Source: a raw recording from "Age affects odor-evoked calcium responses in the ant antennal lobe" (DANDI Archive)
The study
The authors image calcium in the antennal lobe of living clonal raider ants (Ooceraea biroi), about two weeks old (nurse-like) or two months old (forager-like), during five general odorants or two alarm pheromones at 3% or 48%, to ask whether odour coding differs with age.

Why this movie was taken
It is one recording of that collection, not chosen for what it shows: a 61-day-old clonal line B worker given 48% 3-hexanone, a general odorant, triggered from 2.4 to 7.4 s. Another recording from this ant uses the same odour. GCaMP6s in Orco-positive olfactory sensory neurons reports calcium in their axons in the glomeruli. Two-photon, right lobe; up is lateral, right anterior. Top row: mean of 4 planes 25-70 µm deep; bottom: 4 planes 85-130 µm deep; glomeruli elsewhere are missed. Left: fluorescence, contrast set per row; right: dF/F against the first 3 volumes (dark grey none, brighter a rise, black a fall). 40 volumes, 1.21 s apart, 0 to 47.18 s; 0.385 µm per pixel. Planes are aligned in x and y only, so depth shifts can give flicker or mottling; bleaching is uncorrected.

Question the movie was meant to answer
Does calcium in the sensory axons change around the odour, and if so where, when and for how long?

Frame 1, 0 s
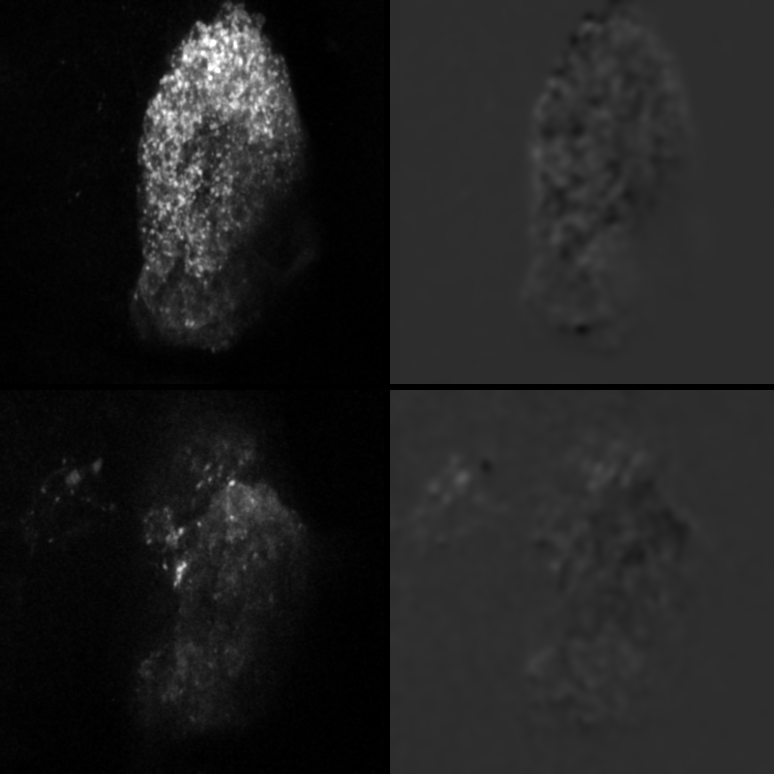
The Orco-positive olfactory sensory neurons are at rest here, their axon terminals filling the antennal lobe before any odour arrives. Their cell bodies sit in the antenna, where each odorant receptor forms a cation channel with Orco. From work in this and other insects, neurons sharing a receptor converge on one glomerulus; odour binding depolarises them, and spikes open calcium channels in the terminals, driving transmitter release onto projection neurons and local interneurons. This ant has about 500 glomeruli, so an odour is expected to raise GCaMP6s in a small subset. The trial asks which of the sampled glomeruli in this old, forager-age worker respond to 3-hexanone, and for how long.

In the shallow planes, terminals pack the lobe with fine bright puncta, densest laterally and posteriorly, weaker anteromedially. Deeper, the labelled neuropil is dimmer, with a few bright clusters along its posterior edge and a sparse separate group further posterior, probably axons or small terminal fields. This brightness mixes sensor amount, axon density, depth and resting calcium, so it does not rank activity. The dF/F shows only weak, mixed mottling, expected because this volume is part of its own baseline; no glomerulus stands out as active.

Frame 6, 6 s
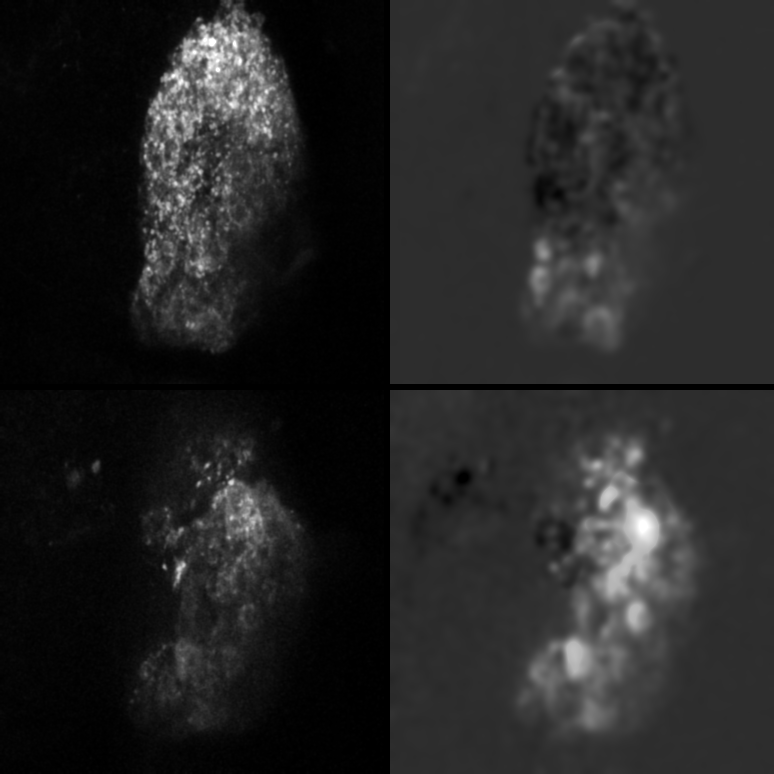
The ant's sensory neurons have begun responding to 3-hexanone, and calcium is rising in the axon terminals of many deep glomeruli. By about 5 s, one compact patch in the lateral half of the deep lobe has doubled its fluorescence, with a weaker one medial to it. One volume later, the first is much stronger and rises join it along most of the deep lobe, including a distinct medial patch. Medial shallow terminals also rise in several small foci, while lateral shallow terminals do not. The roughly 2 s lag after the trigger probably includes odour delivery, and the staggered onsets may reflect receptors of differing sensitivity: in another trial of this ant with the same odour, the same two patches lead.

This looks broader than the small subset I expected. High concentration may recruit weakly tuned receptors, but that other 48% trial is more focal at this stage, so nominal strength alone may not explain the breadth; overlapping planes prevent a count. The separate posterior group had already dimmed by 2.4 s, and scattered puncta lateral to the deep lobe brightened at 3.6 s, before the deep glomeruli, so depth shift is likelier than odour for both. The lateral shallow dimming is similarly ambiguous.

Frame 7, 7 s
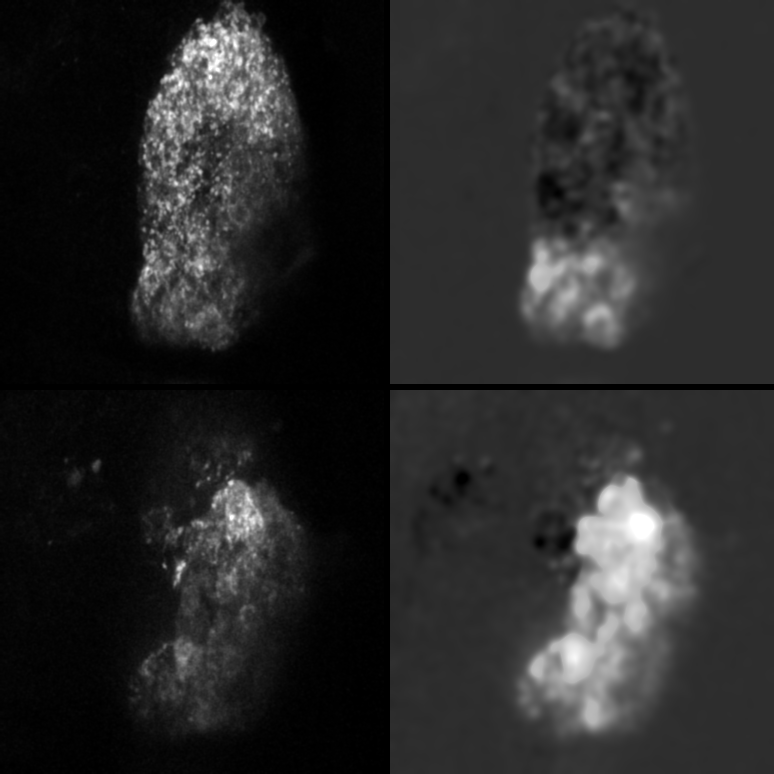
Calcium is still climbing in the sensory terminals as 3-hexanone stimulation continues, and many more glomeruli have joined the response. The deep rises that were separate at 6 s now nearly merge along the posterior and central lobe, while the dim anterior margin rises too, proportionally less than the lobe as a whole. The early lateral and medial patches remain among the strongest, and raw GCaMP6s fluorescence around the lateral one has visibly brightened. Neurons with less sensitive receptors are probably joining while those already firing load more calcium, with slow GCaMP6s summing their spikes. The merging need not mean spread between glomeruli, since plane averaging and scattered light blur borders.

Medial shallow terminals also strengthen, one focus forming a ring, perhaps a glomerulus with axons concentrated in its rim. Lateral shallow terminals still do not rise, so recruitment remains regional. The scattered lateral puncta beyond the deep lobe, up at 6 s, have faded while their neighbours climbed, so depth shift there is likelier than odour.

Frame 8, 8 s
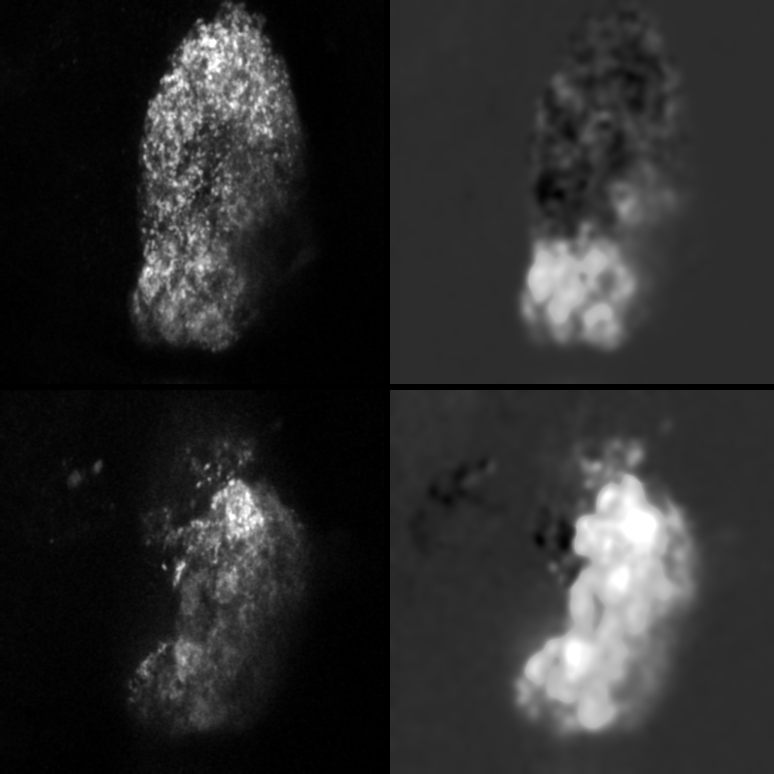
Calcium keeps climbing in the sensory terminals although the odour trigger ended at 7.4 s, about a second before this volume. The roughly 2 s onset lag suggests that 3-hexanone was probably still reaching the antenna, and slow GCaMP6s would also keep fluorescence rising briefly after firing eased, so the trigger's end need not be the neurons' off-time.

The largest new gain is in the medial shallow terminals, where separate foci have strengthened and partly merged and raw fluorescence is brighter. The ring keeps a dimmer centre and a similar one lies beside it, fitting rim-concentrated axons in more than one glomerulus. A small anterior shallow focus also strengthens. In the deep lobe, central and medial patches join the strongest, and the anterior margin rises in step with the rest without closing the gap.

Lateral shallow terminals still do not rise, so the response remains regional. The scattered puncta lateral to the deep lobe are up again, a reversal that still fits depth shift, though odour-driven calcium may contribute.

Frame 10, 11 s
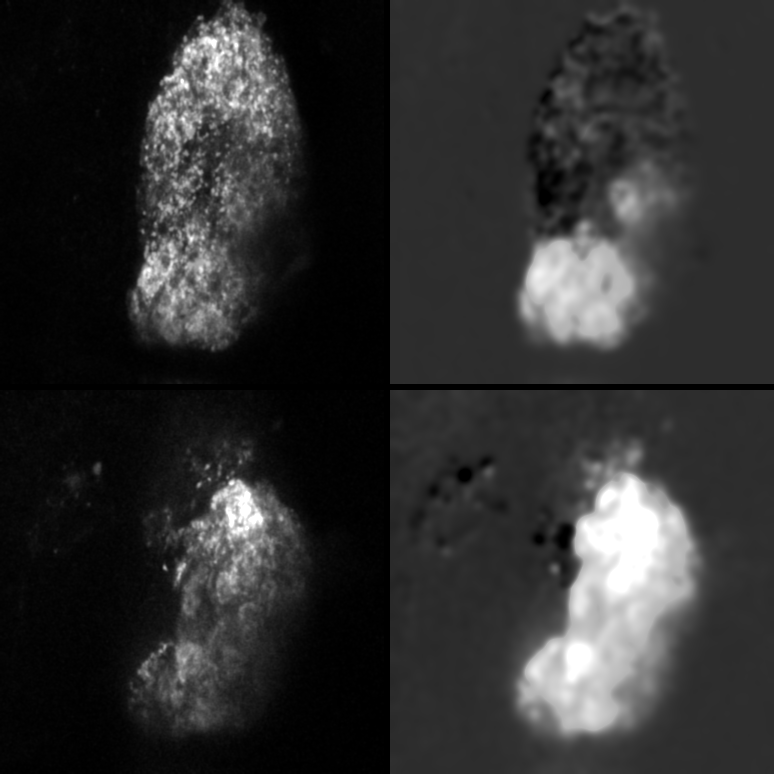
Calcium is still climbing in the sensory terminals at about 11 s, 3.5 s after the trigger ended. That outlasts the 2 s onset lag, so the simple delivery delay I proposed no longer seems enough. Probably 48% odour lingers around or on the antenna, or neurons keep firing after it clears, as fly sensory neurons do for several seconds after intense odour (PMC4994068), with slow GCaMP6s decay adding persistence.

Within the deep lobe, the lateral glomeruli gain most: the strongest patches fuse, and raw fluorescence in the lateral cluster, about six times baseline, brightens further. The dim anterior margin gains on the rest but still shows a smaller fractional rise. Medial shallow terminals fill in, with one ring losing its dim centre and the other keeping only a small gap. Core terminals may lag the rim in the first, but shallow texture also changes between 10 and 11 s, so depth shift could contribute.

Lateral shallow terminals still show no odour-like rise. Bright terminals on the posterior edge of the deep lobe have dimmed by about a quarter since the response began; suppression or displacement could do this. In the separate posterior group, neighbouring spots brighten and darken, supporting movement over inhibition.

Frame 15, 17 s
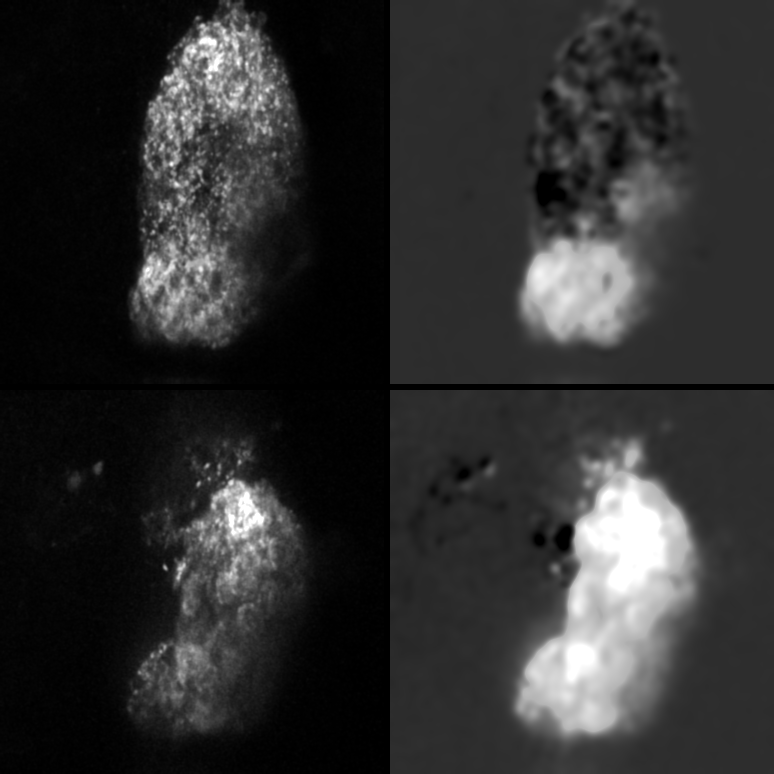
The sensory terminals have held a plateau from about 12 to 16 s and are just beginning to come off it at 17 s, almost 10 s after the trigger ended. Averaged over the responding deep lobe, fluorescence is still more than three times baseline but has slipped by about a tenth from its peak; the strongest lateral patch and the medial shallow terminals have not yet fallen. Such a plateau probably means calcium entry still roughly balanced clearance, since GCaMP6s alone decays much faster (about 0.7 s in mouse sensory neurons, PMC5898788). Lingering 3-hexanone or prolonged receptor firing remain possible, and these frames cannot separate them.

The small gap in the medial shallow terminals stays in one place; its resting fluorescence is low but its fractional rise resembles its neighbours', so it is probably sparsely innervated, not unresponsive. The anterior shallow focus loses its compact shape and drops by over a quarter at 17 s, perhaps the first to recover, though depth shift could contribute.

One posterior patch of lateral shallow terminals, already slightly dim at 6-8 s, darkens to about 25-30% below baseline. Suppressed resting activity or a depth shift is possible; bleaching alone is unlikely, because the lateral-most terminals lose almost nothing.

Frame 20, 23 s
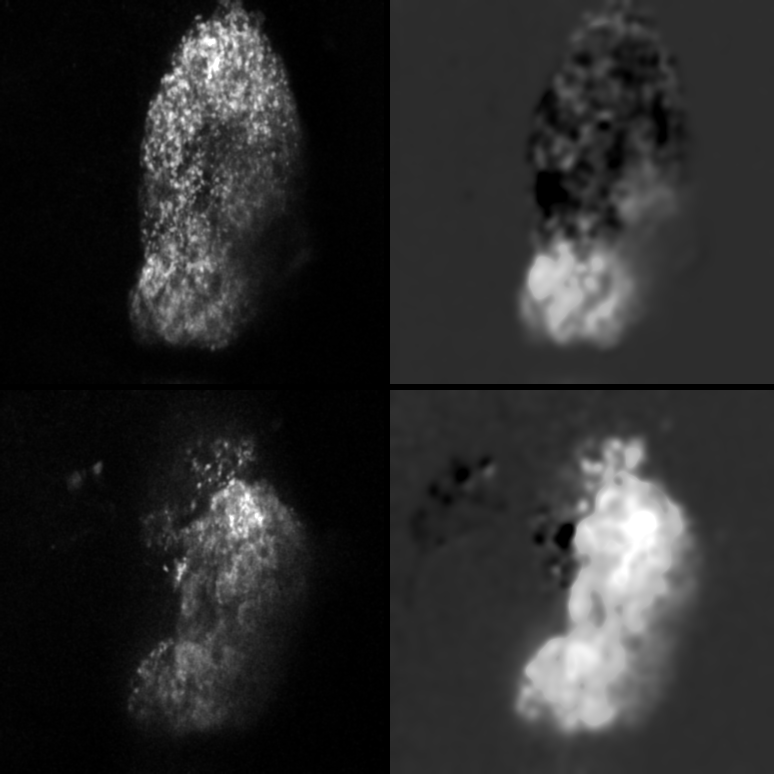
The sensory terminals are now recovering: calcium is falling, unevenly, from about 17 s, some 10 s after the trigger ended. By 23 s the responding deep lobe has lost nearly 40% of its peak rise. In the lateral deep glomeruli, the strongest zone shrinks steadily to a smaller core and raw GCaMP6s fluorescence in the lateral cluster dims. Between this group and the medial one, a weaker patch opens along the posterior side. Calcium nevertheless remains well above baseline across most of the deep lobe.

Medial shallow terminals break up into separate foci as new gaps open beside the earlier one. Their posterolateral patch stays strong while the anterior side fades somewhat faster, and the separate anterior shallow focus has already lost more than half its rise, suggesting that neighbouring glomeruli recover at different rates. The fall takes many seconds, slower than GCaMP6s decay alone should be, so calcium entry is probably tapering off as odour clears or firing winds down. Bleaching may add to it, but would not readily explain the patchiness.

The puncta lateral to the deep lobe nearly vanish at 19 s and return by 23 s, again fitting depth shift.

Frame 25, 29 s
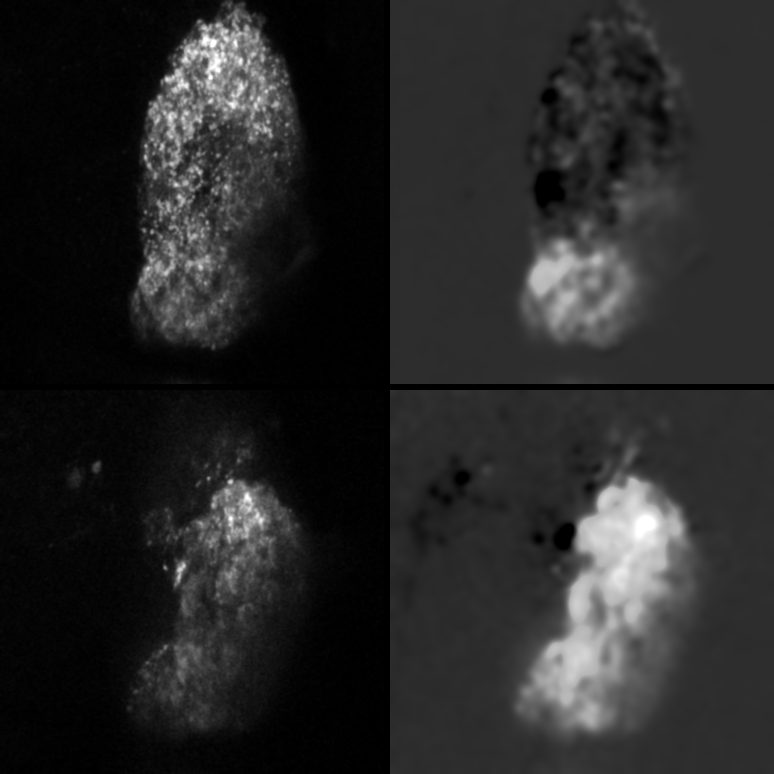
The sensory terminals keep recovering, and glomeruli that looked fused at the plateau separate again as calcium falls. The deep response passes half its peak at about 27 s, roughly 10 s after the fall began. The strongest lateral zone contracts to one compact core, while central and medial patches dim and gaps widen between them, most clearly on the anterior side. The core peaked highest and also keeps the largest share, about 56% of its peak against 43% for the deep lobe. It is probably one or a few glomeruli whose receptors respond best to 3-hexanone, so firing there outlasts the rest. Almost 22 s after the trigger ended, most of the deep lobe is still above baseline, so calcium entry probably continues at a declining rate.

Medial shallow terminals thin to a mesh of rims around dim gaps, with only the posterolateral patch strong, and the anterior focus is down to about a third of its peak. The dark mottling of the lateral shallow terminals partly lifts, which bleaching alone cannot explain. Because the puncta lateral to the deep lobe fade over the same seconds, some below baseline, a depth shift is likelier than release from inhibition.

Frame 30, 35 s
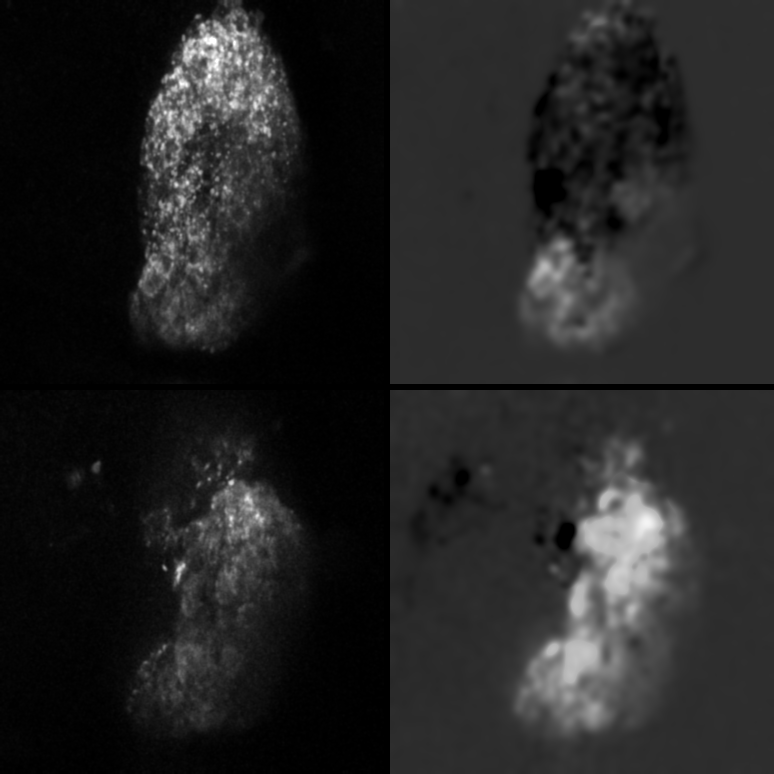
The sensory terminals keep losing calcium across the responding lobe, strong and weak glomeruli together. The posterolateral patch of the medial shallow terminals, which had peaked above its neighbours, breaks into smaller, weaker foci while the rest thins toward baseline. In the deep lobe, the lateral core stands out less sharply and its surroundings thin, most clearly anteriorly and centrally. A blocky medial patch becomes conspicuous, but it falls in step with the lobe, to just under 30% of its peak; it stands out because it peaked higher. The lateral core still keeps nearly 40%. Almost 28 s after the trigger ended, these deep terminals remain well above rest, so residual odour or prolonged firing probably still drives some calcium entry.

The puncta lateral to the deep lobe brighten at 33 s, drop at 34 s and return at 35 s, while the lateral shallow terminals darken, lighten and darken again. That opposite swing between depths fits tissue movement better than inhibition. A rim with a dim centre at the deep lobe's lateral edge persists through these swings, perhaps one glomerulus, although its contrast varies with them.

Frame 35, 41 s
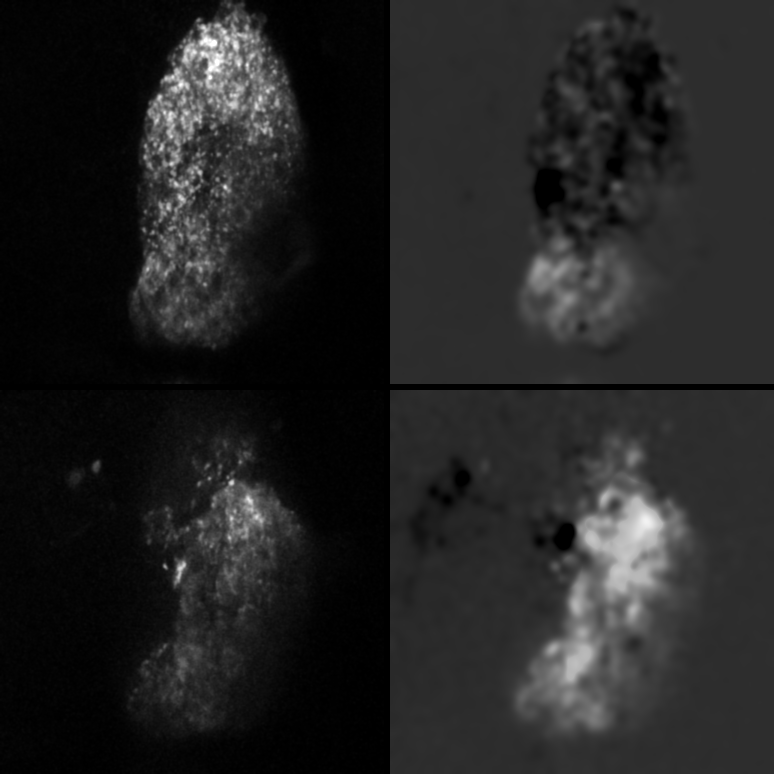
The sensory terminals have nearly stopped recovering: from about 36 s the net loss of calcium is small and close to the flicker between volumes. The deep glomeruli that stood out before remain active almost 34 s after the trigger ended: the lateral core persists, at more than a third of its peak, while thin gaps widen on its posterior and anterior sides. Medial shallow terminals stay weakly raised, as a mesh around dim gaps. The anterior shallow focus, by contrast, is back near baseline by about 38 s, the only responding region to recover fully. The slow tail elsewhere probably reflects residual odour or receptors that deactivate slowly.

The blocky medial patch shrinks at 36-38 s, partly returns at 39 s and is smaller again by 41 s. Because it tends to move with the puncta lateral to the deep lobe, which fall below baseline at 36 s and return by 39 s, these swings are probably depth shift, not calcium.

Lateral shallow terminals lighten as those puncta drop at 36 s, but both are relatively light at 40-41 s, so the opposite swing between depths is only loose. Depth shift remains likeliest, since such quick reversals poorly fit odour inhibition.

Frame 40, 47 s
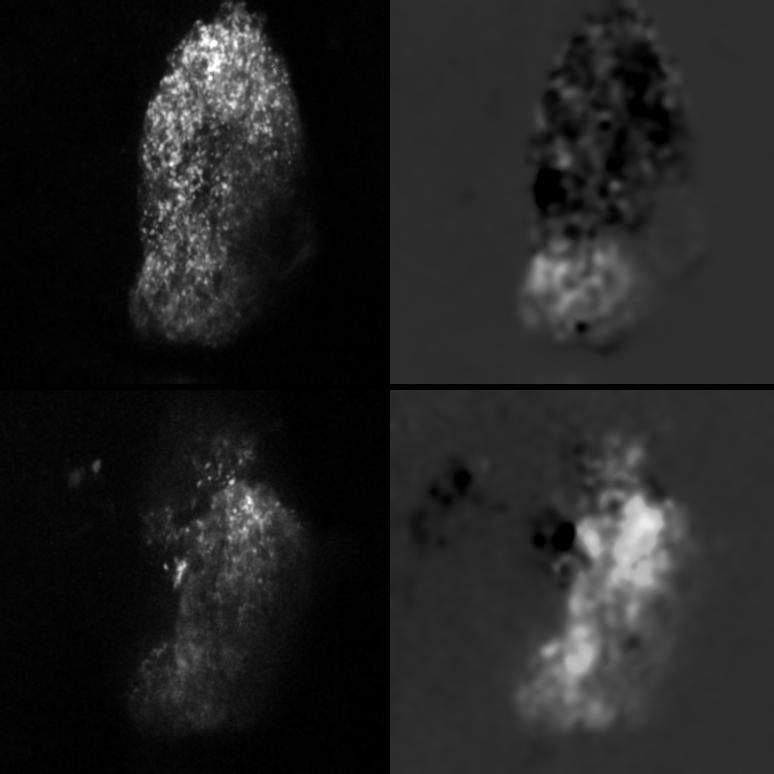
The sensory terminals end the recording without full recovery: about 40 s after the trigger ended, calcium is still raised in many deep and medial shallow glomeruli. It has levelled off: from 41 to 47 s the responding deep lobe holds at about a fifth of its peak rise and the lateral core at about a third, with no measurable further fall. In the deep lobe a lasting gap now divides the lateral core from a small oval patch posterior to it, probably separate glomeruli emerging as calcium declines between them. The medial patch stays compact and distinct, while the dim anterior margin is only weakly raised. Medial shallow terminals remain a weak mesh. Such a long tail probably needs continued calcium entry, from lingering 3-hexanone or slowly deactivating receptors, but the recording ends before showing whether it reaches rest.

The puncta lateral to the deep lobe brighten at 42 s and drop at 44 s, again fitting movement. My quick-reversal argument does not cover the posterior patch of lateral shallow terminals, still more than a third below baseline: a lasting displacement or suppressed resting activity remain possible there, whereas bleaching alone is unlikely, since the lateral-most terminals have dimmed by only a few percent.

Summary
Odorant receptors with Orco depolarise olfactory sensory neurons in the antenna, and their spikes let calcium into axon terminals in the antennal lobe, where GCaMP6s reports it. At 0 s these terminals were at rest. By about 5 s, 2 s into the 3-hexanone trigger, calcium rose in a lateral deep patch and a weaker one medial to it. By 6-8 s most deep glomeruli and the medial shallow terminals had joined, while lateral shallow terminals never showed an odour-like rise. Calcium kept climbing after the trigger ended at 7.4 s, held a plateau from about 12 to 16 s and fell from about 17 s, passing half its deep peak at 27 s. Recovery was uneven: the anterior shallow focus returned to baseline by about 38 s, the medial shallow terminals thinned to a mesh, and the deep lobe resolved into patches, led by a lateral core, that levelled off and were still raised at 47 s. The long response probably reflects lingering odour or prolonged firing, since GCaMP6s decay alone is too fast (PMC5898788).

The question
Partly answered. Calcium clearly rises around the odour: the terminals are near baseline at 0 s, strongly raised at 8 s and on a plateau at 12-16 s, in both raw fluorescence and dF/F. The rise covers most of the deep lobe, the medial shallow terminals and, weakly, an anterior shallow focus. It begins about 2 s after the trigger, starts falling at about 17 s and remains incomplete at 47 s, at about a fifth of the deep peak, so its full duration is unknown. Individual glomeruli cannot be counted because planes are averaged. Apparent decreases are ambiguous because of depth shift. There is no solvent trial, but an alarm-pheromone trial in this ant raised no comparable response, so an air puff alone is an unlikely cause. One trial says nothing about age, and its breadth is not typical: another trial of this ant with the same odour gave a much more focal response.

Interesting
First, calcium outlasts the trigger by about 40 s, with the lateral core keeping most, over a third of its peak. That patch and the other one active at 5 s also lead and dominate the ant's other 3-hexanone trial, so they may house the receptors most sensitive to it; the broad recruitment here may mean that more odour reached the antenna. I am sure of the persistence, unsure of its cause. Measuring odour at the antenna with a photoionisation detector, and testing lower concentrations, would separate residual odour from prolonged firing, which intense odour causes in flies for several seconds (PMC4994068).

Second, the response divides sharply within the shallow lobe: medial terminals respond and lateral ones do not. Lateral glomeruli may receive receptors tuned to other chemicals, such as cuticular hydrocarbons, whose glomeruli form a dorso-caudal cluster in the ants surveyed (PMC12040470); whether these terminals belong to it is unknown. The divide is fairly certain here; its meaning is a guess. A panel of odours including hydrocarbons, imaged in the same ant, would test it.

Third, a posterior patch of lateral shallow terminals dims from about 6 s and stays dark from 12 s, over a third below baseline by the end, and bright terminals on the deep lobe's posterior edge dim in parallel. Bleaching alone is unlikely, because the lateral-most shallow terminals lose only a few percent. Presynaptic inhibition could lower resting calcium there, but displacement is at least as likely; my confidence is low. No-odour trials, a calcium-insensitive second fluorophore and GABA-receptor blockers would distinguish these.

